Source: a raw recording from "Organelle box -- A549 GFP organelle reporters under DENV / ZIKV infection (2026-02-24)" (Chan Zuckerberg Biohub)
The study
Live A549 human lung adenocarcinoma cells, each well carrying one GFP-tagged organelle marker, were imaged in 3D every 6 h on a spinning-disk confocal with dengue virus, Zika virus or no virus (two uninfected wells). The collection allows one organelle to be compared across these conditions over time.

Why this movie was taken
It is one of 9 fields of the Zika well (D4) with this marker; nobody chose it for what it shows, and it may be uneventful. Left: GFP-tagged ATG101, a marker for autophagosome formation sites, as a maximum projection that may not span the whole cell depth, shown with gamma 0.7; the brightest parts can saturate. Right: label-free phase of the same field, one plane. The scale is 0.352 µm per pixel. There are only 4 frames, at 0, 6, 12 and 18 h after the first; filming began a few hours after virus was added, exact delay and dose not given. No channel reports which cells are infected. Cells can move, divide or detach unseen between frames. Bleaching, drift and focus are uncorrected. Fields of one well may overlap and are not independent replicates.

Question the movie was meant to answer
Do the distribution and brightness of ATG101-GFP, and the shape and number of the cells, change over 18 h in a well given Zika virus, and how does this compare with the uninfected and dengue wells?

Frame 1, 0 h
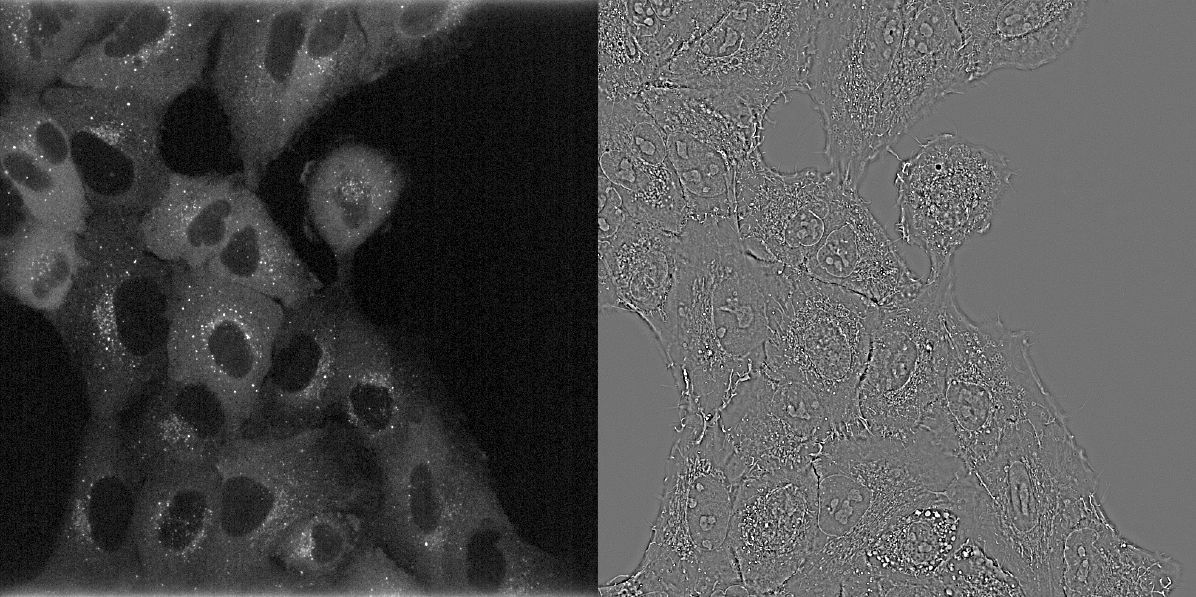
These A549 cells are running autophagy's initiation machinery at what looks like a modest level. ATG101 pairs with ATG13 in the ULK1 complex, alongside FIP200. Other work shows that this complex is mostly spread through the cytosol when nutrients and mTORC1 activity are high, and that starvation or stress gathers it on ER-associated membranes, where it starts autophagosomes. Here ATG101-GFP forms a cytosolic haze largely excluded from nuclei, plus small puncta that cluster beside or around many nuclei, with fewer farther out. Some puncta are probably formation sites, but one time point cannot separate these from tagged protein in other compartments or autofluorescent lysosomes, nor measure autophagic flux. The haze differs between neighbours, probably reflecting expression level and cell thickness.

Zika virus also builds its replication compartments from ER. In other cells its NS4A and NS4B proteins suppress Akt–mTOR signalling and induce autophagy, while its protease cleaves the ER-phagy receptor FAM134B, so infection could change where and how often ATG101 assembles.

Most cells are still spread and joined in a sheet with open gaps, their nucleoli distinct in phase. One more compact cell hangs at the edge, and another low in the sheet is packed with refractile vesicles. Neither appearance identifies infection, so this is an early reference state rather than an uninfected baseline.

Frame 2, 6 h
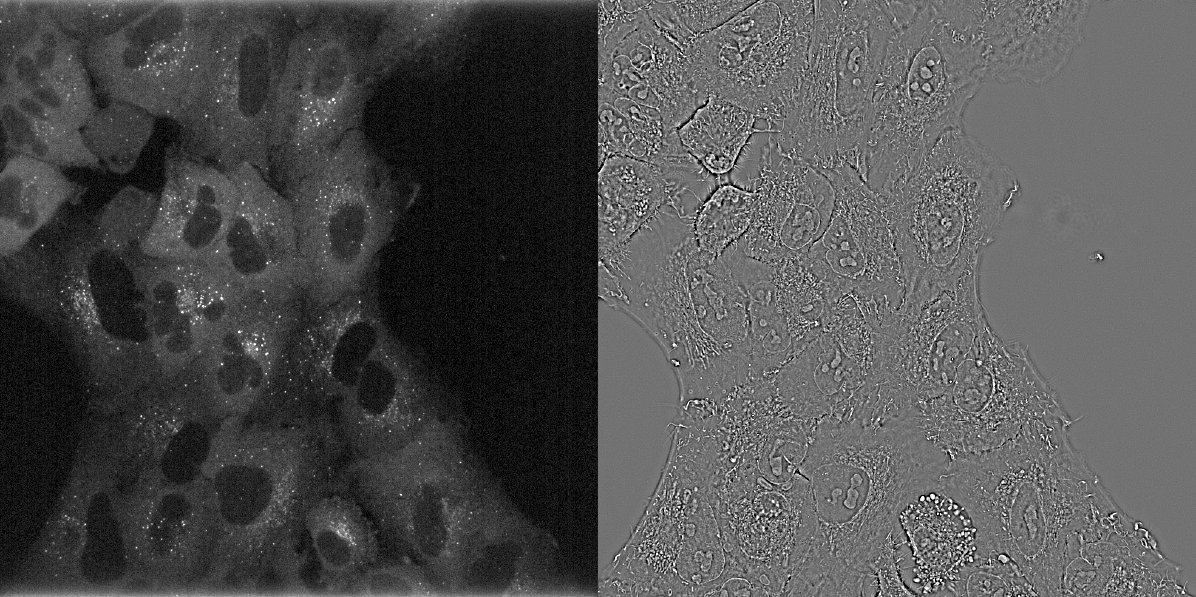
The sheet is still growing and migrating, and its autophagy machinery shows no field-wide shift. Two small, compact cells now face each other across the upper gap, joined by a thin bridge in phase, so they are probably daughters finishing cytokinesis. The large-nucleus cell that had a juxtanuclear cluster there is gone and is their likely parent. Both have even, dim ATG101-GFP, few puncta and no clear nuclear exclusion, as expected if nuclear breakdown mixed the protein through the cell. In other cells ULK1 and ATG13 also turn diffuse in mitosis and are phosphorylated by CDK1, though whether this represses autophagy (PMC7138195) or sustains it (PMC7282624) is disputed.

Near the centre, the cell whose puncta ringed a single nucleus is replaced by two cells with lobed or multipart nuclei and tight juxtanuclear puncta, possibly its daughters after imperfect division. Zika can disturb mitosis, but lobed nuclei were already present at 0 h.

The compact edge cell has probably spread into the sheet, arguing against its having been dying. The vesicle-packed cell remains, rounder and more refractile, which suggests stress but does not identify infection.

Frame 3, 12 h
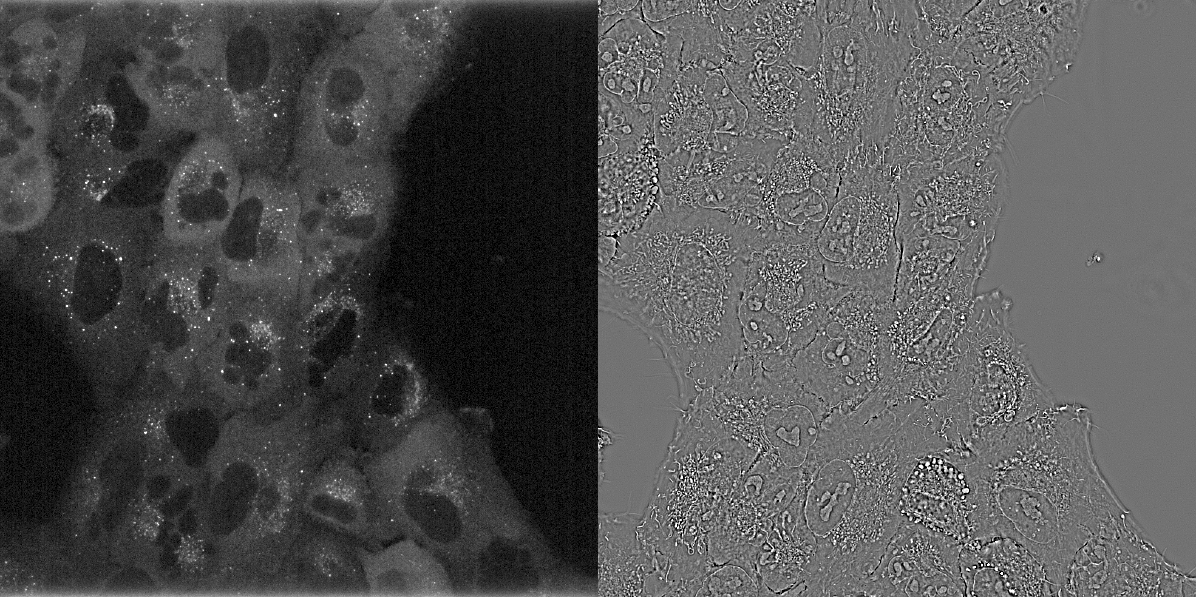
Nuclei are losing their oval outline around compact ATG101 territories, while the dividing pair appears to have re-entered interphase. The upper gap has closed, and two spread cells there, probably the daughters, again exclude ATG101-GFP from their nuclei and hold tight juxtanuclear puncta. In one, the nucleus is already bent round a mottled, GFP-poor zone arched over by puncta. Regathering after mitosis is the plainest reading, though the 6 h gap leaves identity uncertain.

Elsewhere, the cell that had spread in from the sheet's edge with one oval nucleus probably now has a multipart nucleus beside a punctate cluster. Low on the left, one nucleus overlain by puncta is replaced by nuclear lobes set around two separate clusters, possibly after faulty division. Two cells near the open right margin also carry arcs of puncta beside the nucleus. In other cells, Zika gathers ER into a ring-shaped juxtanuclear compartment that dents the nucleus into a bean shape (PMC8699624), so ATG101 could be skirting such a region. A Golgi–centrosome area or vacuoles would look similar, and some lobed nuclei predate this interval.

The haze shows no field-wide rise, and strongly bright puncta are no denser than before. The vesicle-packed cell is still attached, and cells at the left and lower borders are also rich in refractile vesicles, suggesting local stress or lipid storage rather than widespread death.

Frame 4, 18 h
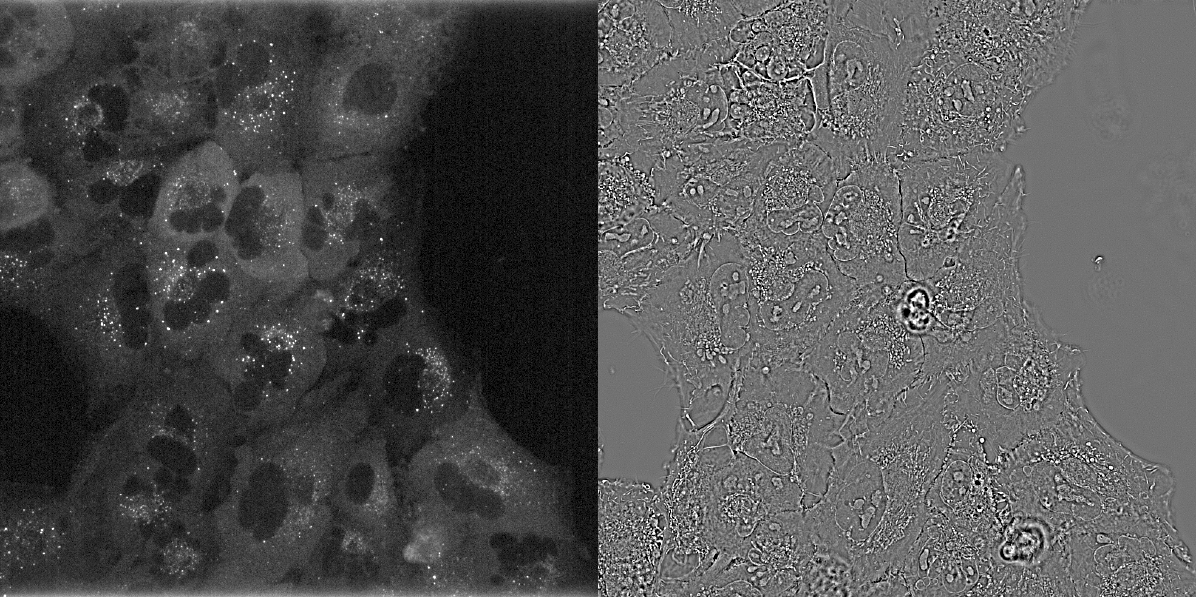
ATG101 is gathering into brighter assemblies in a subset of cells, while total puncta density and cytosolic haze barely change. Strongly bright puncta rise from about 3.6 to 5.7 per 1000 µm² of cell, most visibly in the central cells and the two followed at the right margin, where fine juxtanuclear speckle has become discrete puncta. Several neighbours keep fine speckle, so focus alone is an unlikely cause. More initiation, initiation sites that fail to mature and release the ULK1 complex, or lysosomal accumulation would all look like this.

The juxtanuclear zones are also better defined. In the upper of the two presumed daughters, puncta now form a nearly closed ring about 10 µm across, with a GFP-poor core, in the hollow of a C-shaped nucleus. A right-margin nucleus curves around a punctate territory, and the lower-right cell has a GFP-poor oval bordered by puncta beside its bent nucleus. This strengthens the case for perinuclear remodelling, possibly around Zika replication membranes, but infection remains unproven.

The sheet still advances rightward, yet two neighbours beside that daughter have drawn in to sharp, refractile borders, perhaps retracting under stress. Two compact refractile bodies, central and lower right, are probably dying cells or remnants; the lower-right one holds bright GFP and lies close to where a bright, vesicle-rich cell sat at 12 h. The vesicle-packed cell may have flattened rather than died, as a similar GFP cell remains nearby, weakening the idea of its lasting decline.

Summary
ATG101 works with ATG13 in the ULK1 complex, which starts autophagosomes on ER-associated membranes. Zika virus remodels the same ER. At 0 h these A549 cells held ATG101-GFP as cytosolic haze with fine puncta, many beside nuclei, and most nuclei were smooth ovals. At 6 h a bridged pair of compact cells, probably daughters, had diffuse marker and few puncta. By 12 h the gap had closed, and spread cells there showed nuclear exclusion and juxtanuclear puncta again, as expected after mitosis.

Meanwhile, bent or multilobed nuclei became the majority. At 12 h puncta formed arcs beside several of them, and by 18 h they filled or bordered juxtanuclear territories, in one probable daughter as a ring about 10 µm across inside a C-shaped nucleus. Brighter puncta appeared in a subset of cells, mainly between 12 and 18 h. The sheet kept spreading, and at 18 h two cells had drawn in and two refractile bodies, probably dying cells or remnants, had appeared. Redistribution of initiation machinery around remodelled perinuclear membranes is plausible. Neither viral cause nor increased autophagic flux is established.

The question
Partly. In this field strongly bright puncta rise from about 3.2 to 5.7 per 1000 µm² of cell, while total puncta (25 to 27) and haze barely change. In a second Zika field they rise from 5.7 to 7.6. In three uninfected fields from two wells they fall (5.9 to 4.7, 4.4 to 2.4, 6.1 to 4.0), and in one dengue field they stay near 3.7. This field started below the uninfected ones, so the opposite trend matters more than the level. Haze is similar in all conditions.

By unblinded eye count, bent or lobed nuclei go from about 4 of 24 to about 17 of 22, against roughly a third in uninfected fields at 18 h; the dengue field also has many. Automatic outlines were too poor to confirm this. Cell-free area shrinks here from 29 to 20%, and also in every other field compared, so spreading is not a Zika effect; unseen loss remains possible. The puncta trend therefore goes with the Zika well, but one well, overlapping fields and no infection marker cannot assign it to the virus.

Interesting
1. Nuclei bend around ATG101-bordered zones, increasingly from 0 to 18 h. In SNB-19 cells, Zika builds a ring-shaped ER compartment around the centrosome beside a bean-shaped nucleus, in 23% of infected cells at 12 h after infection and 79% at 24 h (PMC8699624). The match is suggestive, and the second Zika field shows similar zones, but an uninfected field holds at least one. Abnormal mitosis, vacuoles or a Golgi–centrosome area are alternatives. The trend is fairly secure, the cause uncertain. A nuclear dye, NS3 or dsRNA staining, and ER and Golgi markers would test it.

2. Bright ATG101 assemblies appear in some cells while neighbours keep fine speckle (18 h). Unequal infection, stalled autophagosome formation, lysosomal accumulation or expression level could explain this. Confidence in the difference is good, in any mechanism low. Co-staining for FIP200, WIPI2, LAMP1 and NS3, plus LC3 turnover with and without bafilomycin, would separate them.

3. Twice, a cell with one nucleus ringed or overlain by puncta is replaced within 6 h by two groups of nuclear lobes, each with its own puncta (centre by 6 h, lower left by 12 h). Faulty division is one guess, nuclear deformation without division another. Lobed nuclei also occur without virus. Confidence is low. A histone marker imaged every few minutes in infected and uninfected wells would tell.

